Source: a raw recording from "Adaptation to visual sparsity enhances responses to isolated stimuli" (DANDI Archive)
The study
The authors image genetically targeted neurons of the motion-vision pathways in the optic lobe of living, head-fixed fruit flies by two-photon microscopy while the fly views light and dark patterns. They ask whether and how these neurons adapt to stimulus sparsity, that is, whether contrast changes are rare and isolated or dense.

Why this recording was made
It is one of many, covering several cell types and flies, and was not chosen for what it shows. It films Mi1 neurons (ON-pathway medulla cells) expressing GCaMP6f (brighter = more calcium) in a female Drosophila, 2-7 days old (listed genotype +;UASGC6f;R19F01), in one optical plane, excited at 930 nm. Top: fluorescence. Bottom: difference from each pixel's median in this clip (grey none, white brighter, black dimmer). The clip is the first minute of 7 min: 195 frames, 0 to 59.69 s, each averaging 4 raw frames (about 0.31 s) at the stated 13 frames/s; the file also carries a conflicting rate of 3. Background was subtracted and the images smoothed and enlarged. Which stimuli were given, and when, is not recorded; scale and orientation are unknown. Speckle is photon noise, paired black and white edges may be tissue motion, and faint stripes may be stray stimulus light.

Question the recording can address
Does calcium in Mi1 neurons change during this minute, where in the imaged plane, and with what time course?

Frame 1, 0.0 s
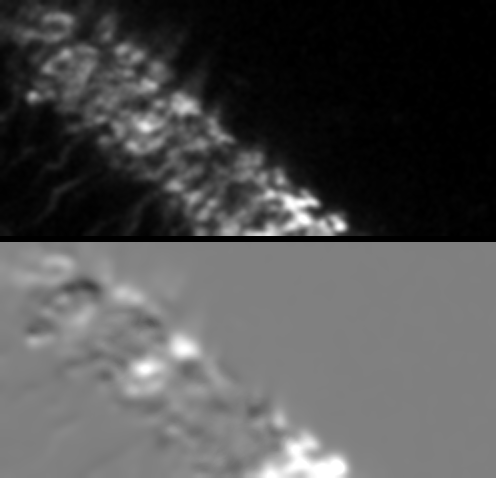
Mi1 neurons repeat once per column across the medulla, carrying brightness increments from each point in visual space. In other work, L1 releases glutamate in darkness and inhibits Mi1 through glutamate-gated chloride channels, and light lifts that inhibition. Removing the channel from Mi1 alone leaves its light responses intact, however, so parallel inputs, and GABA inhibition in the pathway, share the task (PMC6845231). When Mi1 depolarizes, calcium enters, and Mi1 with Tm3 supplies most of the input synapses on T4 motion detectors (PMC5435463). Here GCaMP6f reports that calcium, smoothed by the sensor's kinetics. The experiment asks whether such responses adapt when contrast changes are rare rather than dense.

The knotted band is a medulla layer packed with arbors of many neighbouring Mi1 cells, and thin neurites run away from one face, probably axons linking it to another layer. It may be the proximal terminal layer that meets T4, but a single plane cannot settle that.

Activity is already uneven. Calcium stands well above the clip median in arbors at one end of the band and in two compact mid-band clusters, while most of the remaining arbors sit near their median. Neighbouring columns viewing different light levels could produce this patchiness. Resting fluorescence is not an activity measure across cells, and the paired edges at the opposite end suggest slight tissue displacement, so whether these patches decay as calcium would is the first test.

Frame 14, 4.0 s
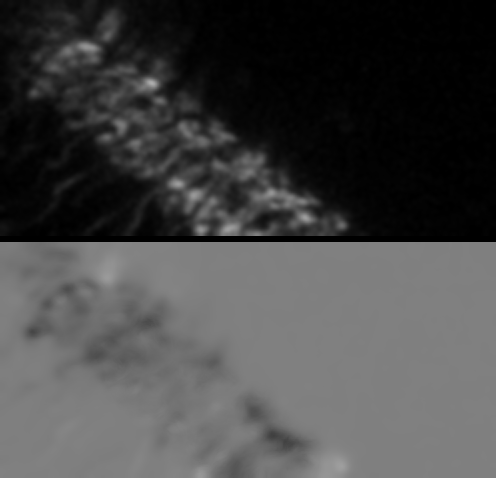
Mi1 calcium first rises along most of the band, then drains away over about 3 s. At 0.3 s arbors from the compact group's half through mid-band to the bright end all brighten together, lifting the mean arbor signal by about a quarter; only the far opposite end does not join. The rise is already fading at 0.6 s, and by 3 s the mean is about two fifths of its peak. The two mid-band clusters lose their excess within about a second. The bright end declines more slowly, its outermost tip staying above median longest, and by 4 s most of the band has begun to recover.

The tissue moves more in these first seconds than at any later time, by about a twentieth of the band's thickness, and the arbor pattern is less like its later form. The loss of signal remains when this movement is allowed for, so calcium clearance explains most of it, although a changing focal plane may exaggerate the bright end.

In other work GCaMP6f decays in a fraction of a second, so a decline with a time constant near 0.9 s probably reflects fading input or lingering calcium as well as the sensor, if the 13 frames/s timing holds. The onset of the display or of imaging could have caused the opening rise; darkening or adaptation to steady light could drive the drop. Without stimulus timing these cannot be separated.

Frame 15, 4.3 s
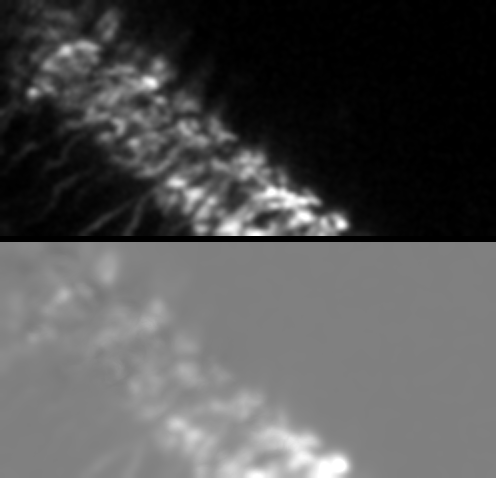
Calcium in the Mi1 arbors jumps along nearly the whole band, almost doubling the mean arbor signal within one 0.3 s frame after several low seconds. Arbors that lay below their median at 4.0 s are now above it. The rise is steepest at the end where dark patches had formed along the outer margin, and weaker and patchier toward the other. Some thin neurites brighten too, so calcium probably also rises along the axons.

Such a shared onset suggests a common input rather than independent columns. In another fly of this dataset Mi1 also surges at nearly the same clip time, 4.0 s, as expected of a response locked to a shared stimulus programme. A broad light increment that disinhibits many Mi1 cells at once is probably the cause, with the gradient reflecting uneven light or contrast across their receptive fields.

The rise follows the arbors' own outlines, as calcium would and diffuse stray stimulus light would not. The dark surroundings are weaker evidence, because background was subtracted from every frame. The arbor pattern largely holds its place, favouring calcium over sideways movement, though a focus shift could add to the gain. Whether the rise decays or persists will show if it is transient.

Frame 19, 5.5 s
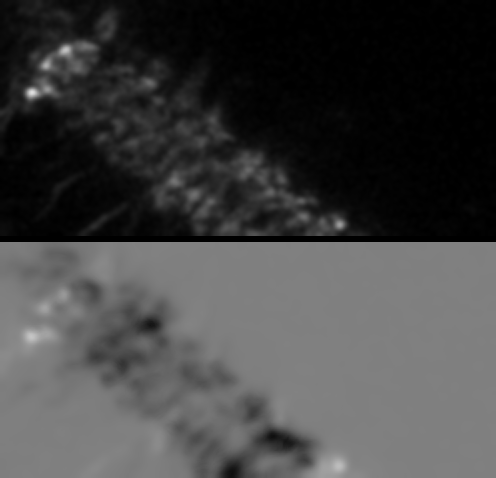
The shared Mi1 response is transient. Calcium falls in most arbors as soon as it has peaked, returning near the median by 4.6 s and below it by 4.9 s, then sinking more slowly to 5.5 s. The strongly responding end drops steeply too, although its outermost tip stays above median throughout. Since the arbors dim in place, calcium clearance fits better than displacement.

This fall is faster than the earlier multi-second decline, supporting the idea that prolonged input, not the sensor alone, shaped that one. The drive here was probably a brief light increment, or a step to which Mi1 responds transiently; renewed L1 inhibition could hasten the fall. Being below the median is not proof of inhibition, because frequent responses would raise the median above rest.

The compact group at the opposite end splits. Its outer edge stays well above median and even strengthens by 5.5 s, perhaps because those columns view a later or longer increment, while its inner side loses calcium and falls below median. Such a bright margin beside a dimming one could also come from a small tissue or focus shift, so this local difference is weaker evidence than the shared fall.

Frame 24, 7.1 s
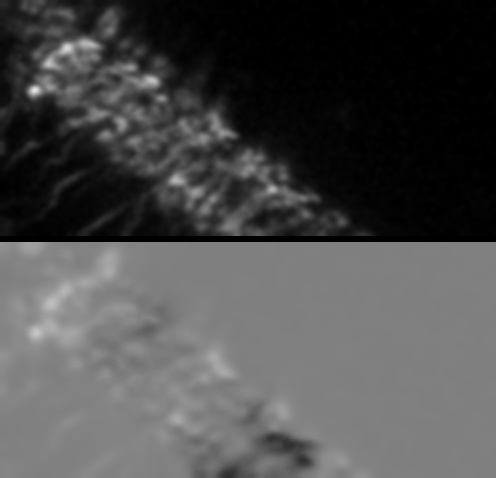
Mi1 calcium climbs back through most of the band in steps, and in a different pattern from the last response. Arbors in the middle and toward the compact group's end stay low until 5.8 s, recover partway at 6.2 s, creep upward until 6.8 s, then jump at 7.1 s to near or above their median. The jump is strongest in the compact group and in arbors beyond it that had been below median, and several thin neurites brighten, consistent with calcium rising along the axons.

The end that rose most at 4.3 s now lags: its margin stays far below median, and its bright tip has faded. This reversed gradient argues against fixed differences in indicator expression and suggests light increments reaching different columns at different times, each relieving inhibition locally.

Only the outer edge of the compact group stays elevated throughout, favouring sustained drive to a few columns there; its inner side recovers from below median and joins the jump at 7.1 s. Strands at the lagging end change shape, so a focus shift may contribute.

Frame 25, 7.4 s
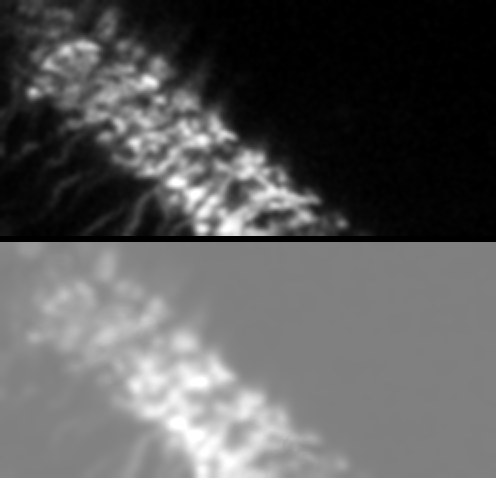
Calcium surges through nearly the whole Mi1 band within one frame, the strongest response so far. It peaks in mid-band arbors and those next to them toward the lagging end, which more than double their median signal. The tip of that end swings from about half its median at 7.1 s to modestly above it, and so is still behind. Arbors around the compact group, which jumped a frame earlier, gain little more, and its outermost bright spot fades. One thin neurite leaving the responding region brightens, so calcium probably rises along some axons too.

The response therefore travels from the compact group's end toward the tip, about a frame per half band. An increment whose edge crosses neighbouring receptive fields in turn is the likeliest cause. Another fly's Mi1 cells surge at nearly the same clip time, which favours the stimulus over any private event in this animal. The arbors brighten within their own outlines, unlike diffuse stray light, although a small focus change could add to the gain.

At 4.3 s the rise was steepest at the tip, and now it is steepest in mid-band, so no fixed gradient of responsiveness or GCaMP6f level explains both. Mean signal exceeds that of 4.3 s by about a third, so there is no obvious adaptation over 3 s, but unknown stimulus strengths prevent a test.

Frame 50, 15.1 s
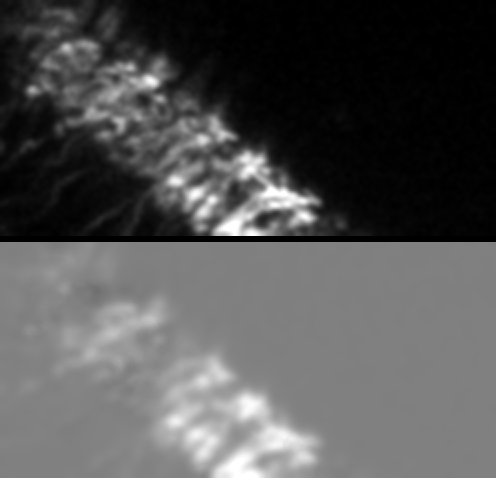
Mi1 calcium stays high for about six seconds after the surge and is then topped by the strongest response so far. The surge first reaches the tip, which peaks at 7.7 s, completing a passage along the band. Calcium then clears only partly, and from 9 to 13 s the mean arbor signal stays about 1.6 times its clip median. Within this plateau neighbouring blocks differ: at 8.3 to 8.9 s a strip between the compact group and mid-band is below or near its median across the band's thickness while both sides are elevated, and it refills by 11 s.

At 12.9 s the tip surges, and at 13.2 s mid-band and the compact group's half follow, so this response runs from the tip inward, opposite to the one at 7.1 to 7.7 s. It is over within about half a second. By 15.1 s two active blocks flank a near-median gap.

A light edge moving one way and then the other would drive columns in these two orders and would rule out a fixed delay along the band. Another fly's Mi1 cells surge at nearly the same time, 12.9 s. The plateau probably reflects denser or sustained light, or a change in the fly's state; its steady arbor outlines make focus unlikely. A surge this large on top of a raised baseline shows no obvious adaptation.

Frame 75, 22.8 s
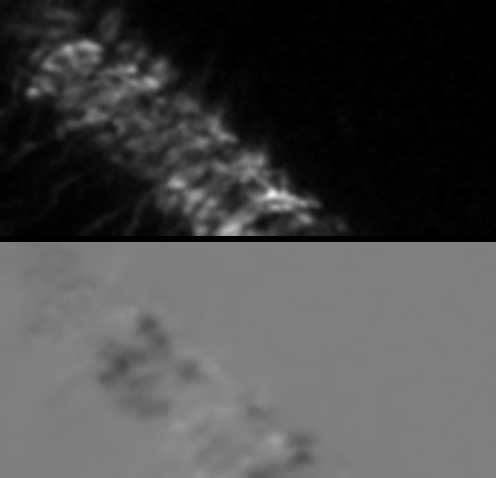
Mi1 calcium drains from its plateau, then a surge passes along the band and leaves almost every arbor low. The near-median gap at 15.1 s refills by 16.3 s, and most of the band is elevated at 17.5 s, but the mean signal falls by about a third between 15 and 19 s. By 19.1 s the strongly responding end is below its median while mid-band arbors are still above it.

The surge begins in mid-band at 19.4 s, fills mid-band by 19.7 s, spreads toward the end at 20.0 s and is strongest there at 20.3 s, by which time mid-band is fading and the compact group is below median. It thus takes about a second to pass, in the order seen at 7.1 to 7.7 s and opposite to that at 12.9 to 13.2 s. A light edge that crosses these receptive fields in alternate directions every six to seven seconds would produce this. Another fly's Mi1 cells surge at 19.4 s.

By 21.5 s most arbors are low, and by 22.8 s some recover, leaving a low block beside mid-band and a low tip. The drop and return at the end show that its calcium clears between responses. The shared low probably reflects darkening and renewed inhibition, or simply no recent increment. Slight tissue displacement near 20.3 s may contribute to the dark patches at the compact group's end.

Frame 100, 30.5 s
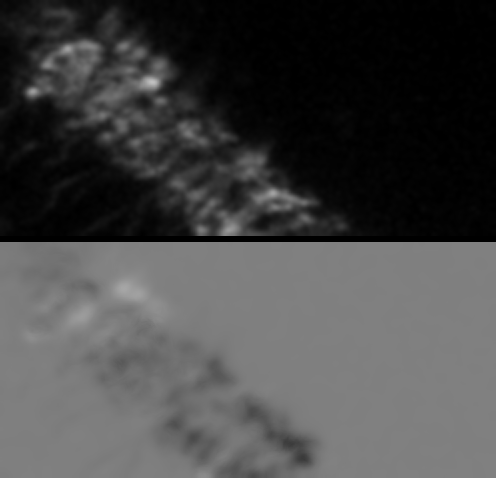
A broad Mi1 response crosses the band at 25.2 to 25.8 s, then calcium falls almost everywhere and stays low for several seconds. The compact group and arbors near the tip climb first, through 24 s, while the tip itself is still low. The tip jumps above its median at 25.2 s with mid-band still near median; mid-band surges at 25.5 s to about double its median; and arbors at and beyond the compact group are highest at 25.8 s, when the tip is already below median again. Several thin neurites brighten with the arbors and later fade, supporting calcium changes along the axons.

The response therefore peaks and clears from the tip inward, opposite to that at 19.4 to 20.3 s and about six seconds after it. A light edge sweeping alternately in the two directions fits this well; another fly surges at 25.2 s.

By 28.0 s nearly the whole band is below median. Such a prolonged low fits inhibition in darkness, or simply a pause without increments, and may lie closer to rest than the median does. At 30.5 s only a few arbors near the compact group are at or just above median, too little to call a response. Tissue displacement between 24 and 27 s roughens the fine pattern but cannot produce an ordered surge. The peak resembles that at 20 s, so no adaptation is obvious.

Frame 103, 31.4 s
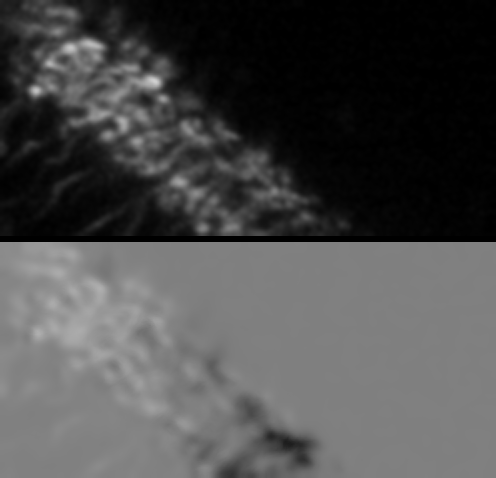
Mi1 calcium rises abruptly across the half of the band that includes the compact group, while the strongly responding end sinks further below its median, so the prolonged shared low breaks up regionally. Arbors between the compact group and mid-band recover slightly at 30.8 s and slip back at 31.1 s. Within the next frame they rise above median together with the compact group, and arbors beyond it rise most. Neurites beside this half swing from about a fifth below their median to nearly half above it, consistent with calcium entering the axons.

A light increment confined to these columns' part of visual space, relieving inhibition there, probably drives the jump, while the other end receives none or darkens. Fine detail in the arbors is no sharper than usual, and the two halves change in opposite directions, so a focus shift is an unlikely source of the gain. The jump comes about six seconds after the last broad response and starts at the opposite end from it, so it could be the leading edge of another passage along the band. What the remaining arbors do next will test that.

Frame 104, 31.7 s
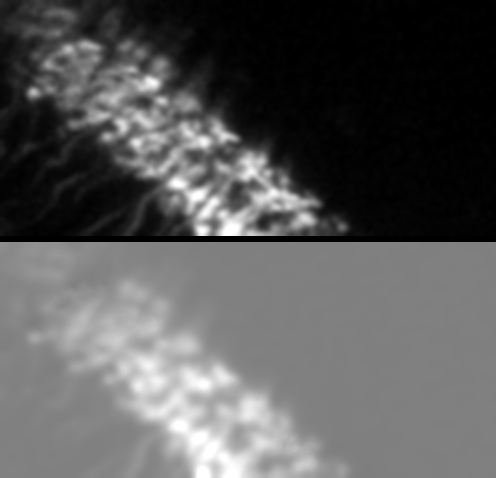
Calcium surges in Mi1 arbors from mid-band through the strongly responding end, so the half that was below its median at 31.4 s is now the brightest. The response therefore reaches this half about one frame after the compact group's half. A light edge crossing their receptive fields in sequence, or two separate increments, could each relieve inhibition in that order; a single lag at 0.3 s sampling cannot separate them, but the same order was seen at 7.1 to 7.7 s and 19.4 to 20.3 s.

These arbors brighten within the same network outlines, and a neurite leaving the responding region brightens with them, favouring calcium entry over a focus shift. Arbors between the compact group and mid-band rise further. The compact group and the arbors beyond it weaken but remain above their median, so the columns that led are already beginning to clear their calcium.

The strong response after several low seconds could reflect recovery from adaptation, but a stronger stimulus would look the same.

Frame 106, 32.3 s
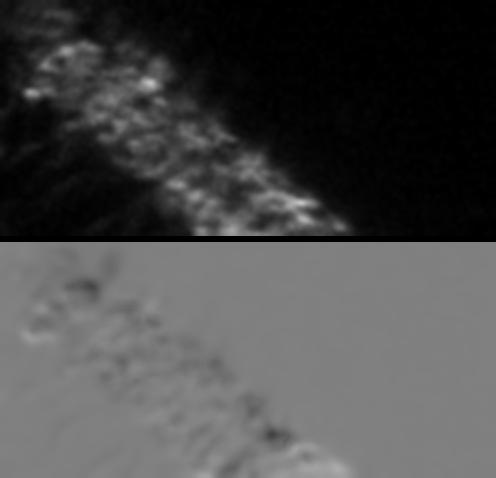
The Mi1 response proves brief and ends in the order it began, as expected if a light increment reaches successive columns. Calcium drops across the arbors from the compact group to mid-band and through most of the strongly responding end, losing most of its rise by 32.0 s and settling near or slightly below median by 32.3 s. The outermost tip, barely elevated at 31.7 s, instead peaks at 32.0 s and then partly declines. With the compact group's half leading at 31.4 s, this third step strengthens the case for a moving edge over two separate increments, though staggered flashes could do the same.

A fall completed in about 0.6 s is compatible with GCaMP6f decay once drive stops; renewed L1 inhibition could stop it, but so could Mi1's own transient response to sustained light. Paired edges at both ends and fainter neurites suggest slight movement or defocus, so the small residual differences at 32.3 s are poor evidence of calcium.

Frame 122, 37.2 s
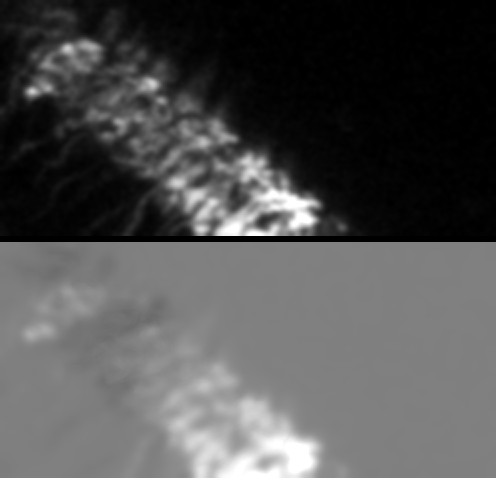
Mi1 calcium keeps regrouping in blocks, and the strongly responding end closes the interval with a surge comparable to the earlier ones. At 33.2 s a block spanning the band near that end rises while arbors beside the compact group fall. By 33.8 s those arbors are high, mid-band is low and the end's block is fading. The opposition returns at 34.8 s, with the active block nearer the tip. At 35.7 s a mid-band patch rises instead, and at 36.3 s the far end is lowest. By 37.2 s that end surges, grading into mid-band, and a neurite leaving it brightens.

Independent light and dark patches reaching different columns probably drive the local blocks, though lateral inhibition could sharpen the contrast. They are weaker and less ordered than the broad responses, which suggests two kinds of input: local changes in between, and an increment that crosses the whole band about every six seconds. The surge at 37.2 s falls on that rhythm and begins at the tip, as the response at 25.2 s did. Sharper arbors after 32.3 s suggest a small focus recovery, but it cannot produce opposite changes in neighbouring blocks. A strong surge after repeated activity shows no obvious adaptation, with stimulus strength still unknown.

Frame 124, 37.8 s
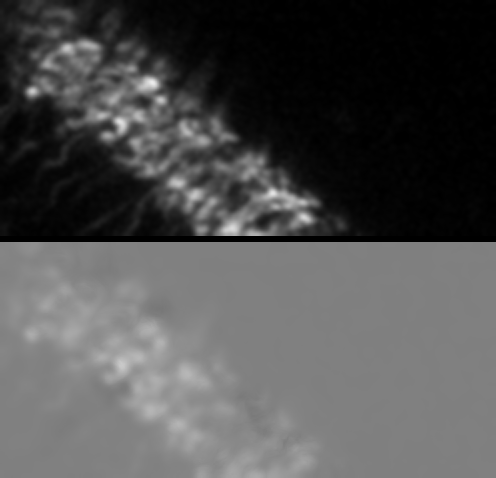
The Mi1 response spreads from the strongly responding end to the rest of the band, then collapses within about half a second. At 37.5 s, arbors between the compact group and mid-band swing from below median to strongly elevated, while the end that surged first is already losing calcium. The compact group and arbors beyond it rise less. Several neurites brighten with the arbors and then fade, consistent with calcium briefly entering the axons. By 37.8 s the end has lost most of its surge, leaving modest elevation mainly from the compact group's half to mid-band.

This order is opposite to that at 31.4 to 31.7 s, so a fixed difference in response latency along the band cannot explain both. Light increments probably reached the columns at different times, either as an edge moving the other way or as staggered patches. Opposite changes at 37.5 s argue against focus as the main cause. The quick fall fits a brief increment or Mi1's own transient response; renewed L1 inhibition could hasten it.

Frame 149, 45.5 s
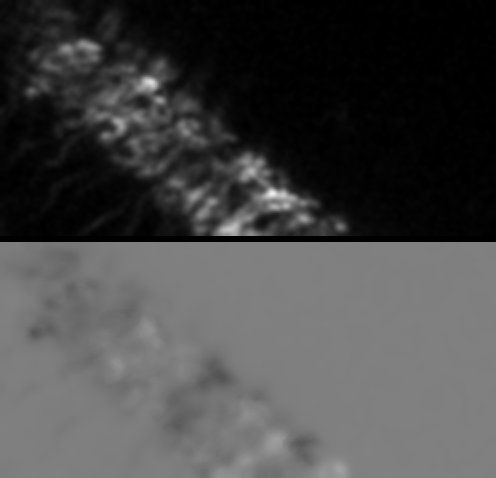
Mi1 calcium first regroups into narrow blocks, then surges along the band from the compact group's side to the tip. At 39.1 s the compact group's end falls below its median while mid-band stays elevated, and by 40.3 s activity is concentrated in a mid-band block and near the tip. By 41.8 s the active block lies closer to the compact group. It intensifies in place by 43.1 s, with neighbouring neurites brightening, as the strongly responding end's outer margin stays low.

At 44.0 s that block and mid-band surge together to about double their median while the tip rises little. At 44.3 s the tip half is strongest and mid-band is fading, and the outermost tip follows at about 45 s, when the compact group is deep below median. By 45.5 s only modest patches remain. This passage takes about a second, in the order seen at 19.4 to 20.3 s and opposite to that at 37.2 to 37.5 s, so sweeps have alternated in direction about every six seconds.

A light edge sweeping back and forth is the likeliest cause of the broad surge, and local increments of the separate blocks, whose strengthening in place suggests sustained or repeated input. The surge is somewhat weaker than that at 37.5 s but similar to those at 20.0 and 25.5 s, so it shows no clear adaptation. The ordered collapse favours calcium clearance over a focus shift.

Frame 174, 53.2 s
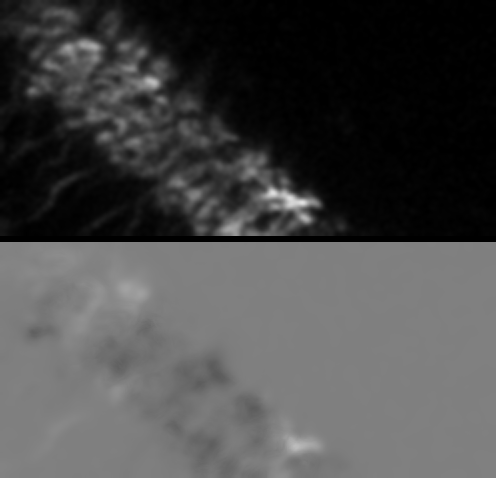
Mi1 calcium shifts between small blocks of columns, with one broad response between 49.5 and 50.2 s. The compact group and adjacent arbors are active at 46.8 s. By 48.0 s they have faded while the next block toward mid-band is strongly elevated across the band's thickness, and a small patch lights at the tip.

At 49.5 s the tip and that block rise while the arbors between them stay near median. At 49.8 s the whole band is elevated, lifting the mean signal about half above its median. By 50.2 s the tip has cleared while the compact group's half is still bright, with arbors beyond the compact group highest. The response thus peaks and clears from the tip inward, the reverse of 44.0 to 45 s and about six seconds later, continuing the alternation of sweeps; another fly surges at 49.2 s.

By 50.8 s most of the strongly responding half, including the tip, is below median. From 51.1 s the tip surges again, peaks near 51.7 s and stays high to 52.6 s beside arbors that are deeply low; by 53.2 s it has declined and they have partly recovered. A light-dark border across neighbouring receptive fields probably explains this contrast, though lateral inhibition could deepen it. One neurite is still bright at 53.2 s although nearby arbors are low, so it may belong to other columns.

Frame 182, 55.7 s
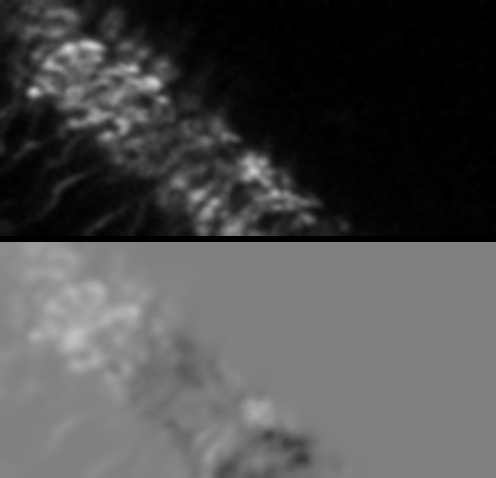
Mi1 calcium passes between neighbouring columns at the strongly responding end, then concentrates around the compact group. As the tip fades, a narrow strip of arbors beside it becomes intensely active at 54.2 to 54.5 s. It crosses the band's thickness, as one or a few columns should. By 54.8 s it is fading and the tip is below median, while arbors next toward mid-band rise; by 55.4 s the strip has lost its surge, leaving a small active patch beside it.

This inward sequence could reflect a moving light edge, but a block nearer the compact group also brightens at 54.2 s and is low by 54.8 s, so staggered local increments fit the whole band better. The compact group rises unevenly, then strongly with its neighbours at 55.7 s, while mid-band and the tip stay low. Local relief of inhibition probably drives each rise.

The neurite noted at 53.2 s stays above its own median through these reversals and brightens again at 55.7 s with the compact group's half, as the neurites next to it do. It therefore probably carries calcium for columns other than the arbors nearest it, rather than failing to report activity.

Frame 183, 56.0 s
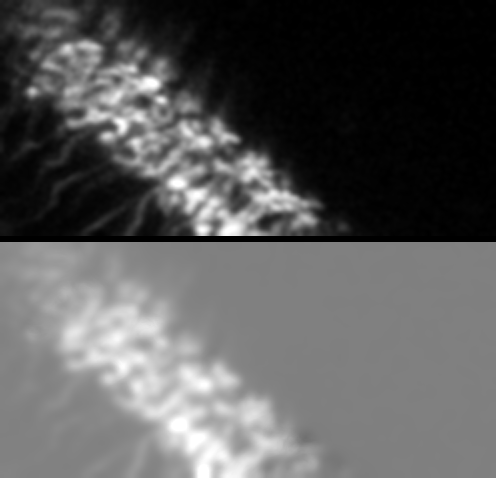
Mi1 calcium surges from the compact group's neighbours through mid-band to the strongly responding end within one frame, one of the broadest responses in this minute. Mid-band arbors swing from below median to about double it, and the deeply low tip rises modestly above median. The compact group and the arbors beyond it, which led at 55.7 s, gain little more, and the group's outermost spot is already fading.

A broad light increment reaching successive columns probably drives this. The lead of about 0.3 s repeats that at 31.4 to 31.7 s, and the surge comes about six seconds after the tip-first response at 49.8 s, so direction has alternated again. Another fly's Mi1 cells surge at nearly the same clip time, 55.7 s, which ties the response to the stimulus programme. Arbors brighten within stable outlines, favouring calcium over focus or diffuse stray light.

A neurite leaving the responding region doubles its signal in this frame, while neurites beside the compact group that rose at 55.7 s are falling back, so axonal calcium follows the same sequence as the arbors. A surge this strong so late shows no obvious run-down, but unknown stimulus strength still prevents an adaptation test.

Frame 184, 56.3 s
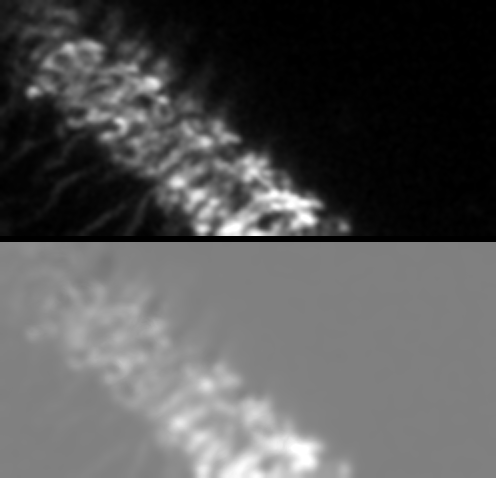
The Mi1 response moves on to the outermost tip while the columns that fired earlier clear their calcium. Arbors at the tip, only modestly elevated at 56.0 s, now carry the strongest signal in the band. Those from the compact group to mid-band lose most of their surge, and arbors between mid-band and the tip keep an intermediate elevation. The neurite that brightened with the surge fades too, consistent with brief axonal calcium.

Onset therefore runs from the compact group at 55.7 s, through most of the band, to the tip, repeating the order of 31.4 to 32.0 s. An edge sweeping quickly across neighbouring receptive fields, relieving L1 inhibition in turn, now fits better than a local increment followed by a single broad one, though staggered increments remain possible. The opposite order at 37.2 to 37.8 s argues against a fixed delay at the tip. Rise and fall in adjacent arbors with stable outlines favour calcium over focus. The rapid fall suggests that drive was brief or that Mi1 responded transiently.

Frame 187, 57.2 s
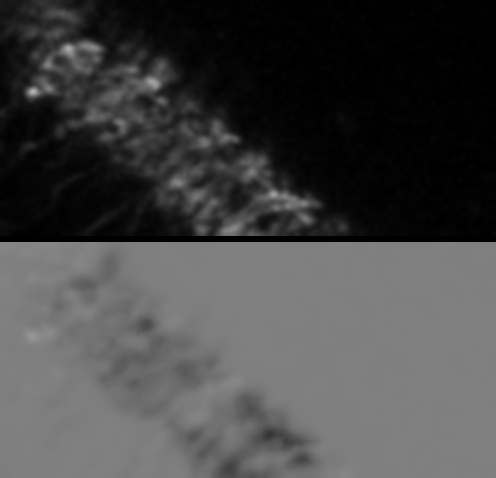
Mi1 cells clear the calcium left by the sweeping response, and no comparable response follows, so most of the band settles into a shared low. The outermost tip, last to peak, loses most of its surge by 56.6 s but is still elevated then, as are weaker patches near the compact group. By 56.9 s most arbors are below median, and by 57.2 s the tip has sunk further and is among the lowest regions. The steep, then slower fall is what GCaMP6f would show as calcium decays toward rest after drive ends.

Renewed L1 inhibition could help, but loss of excitation or Mi1's own transience would suffice. The tip's deep low is not evidence of stronger inhibition: the difference is absolute, so brighter, often-active arbors have further to fall. Arbors dim within stable outlines, favouring calcium clearance, although the darker outer margin hints at slight tissue shift. A small spot at the compact group's edge is above median at 57.2 s, too isolated to call a new response.

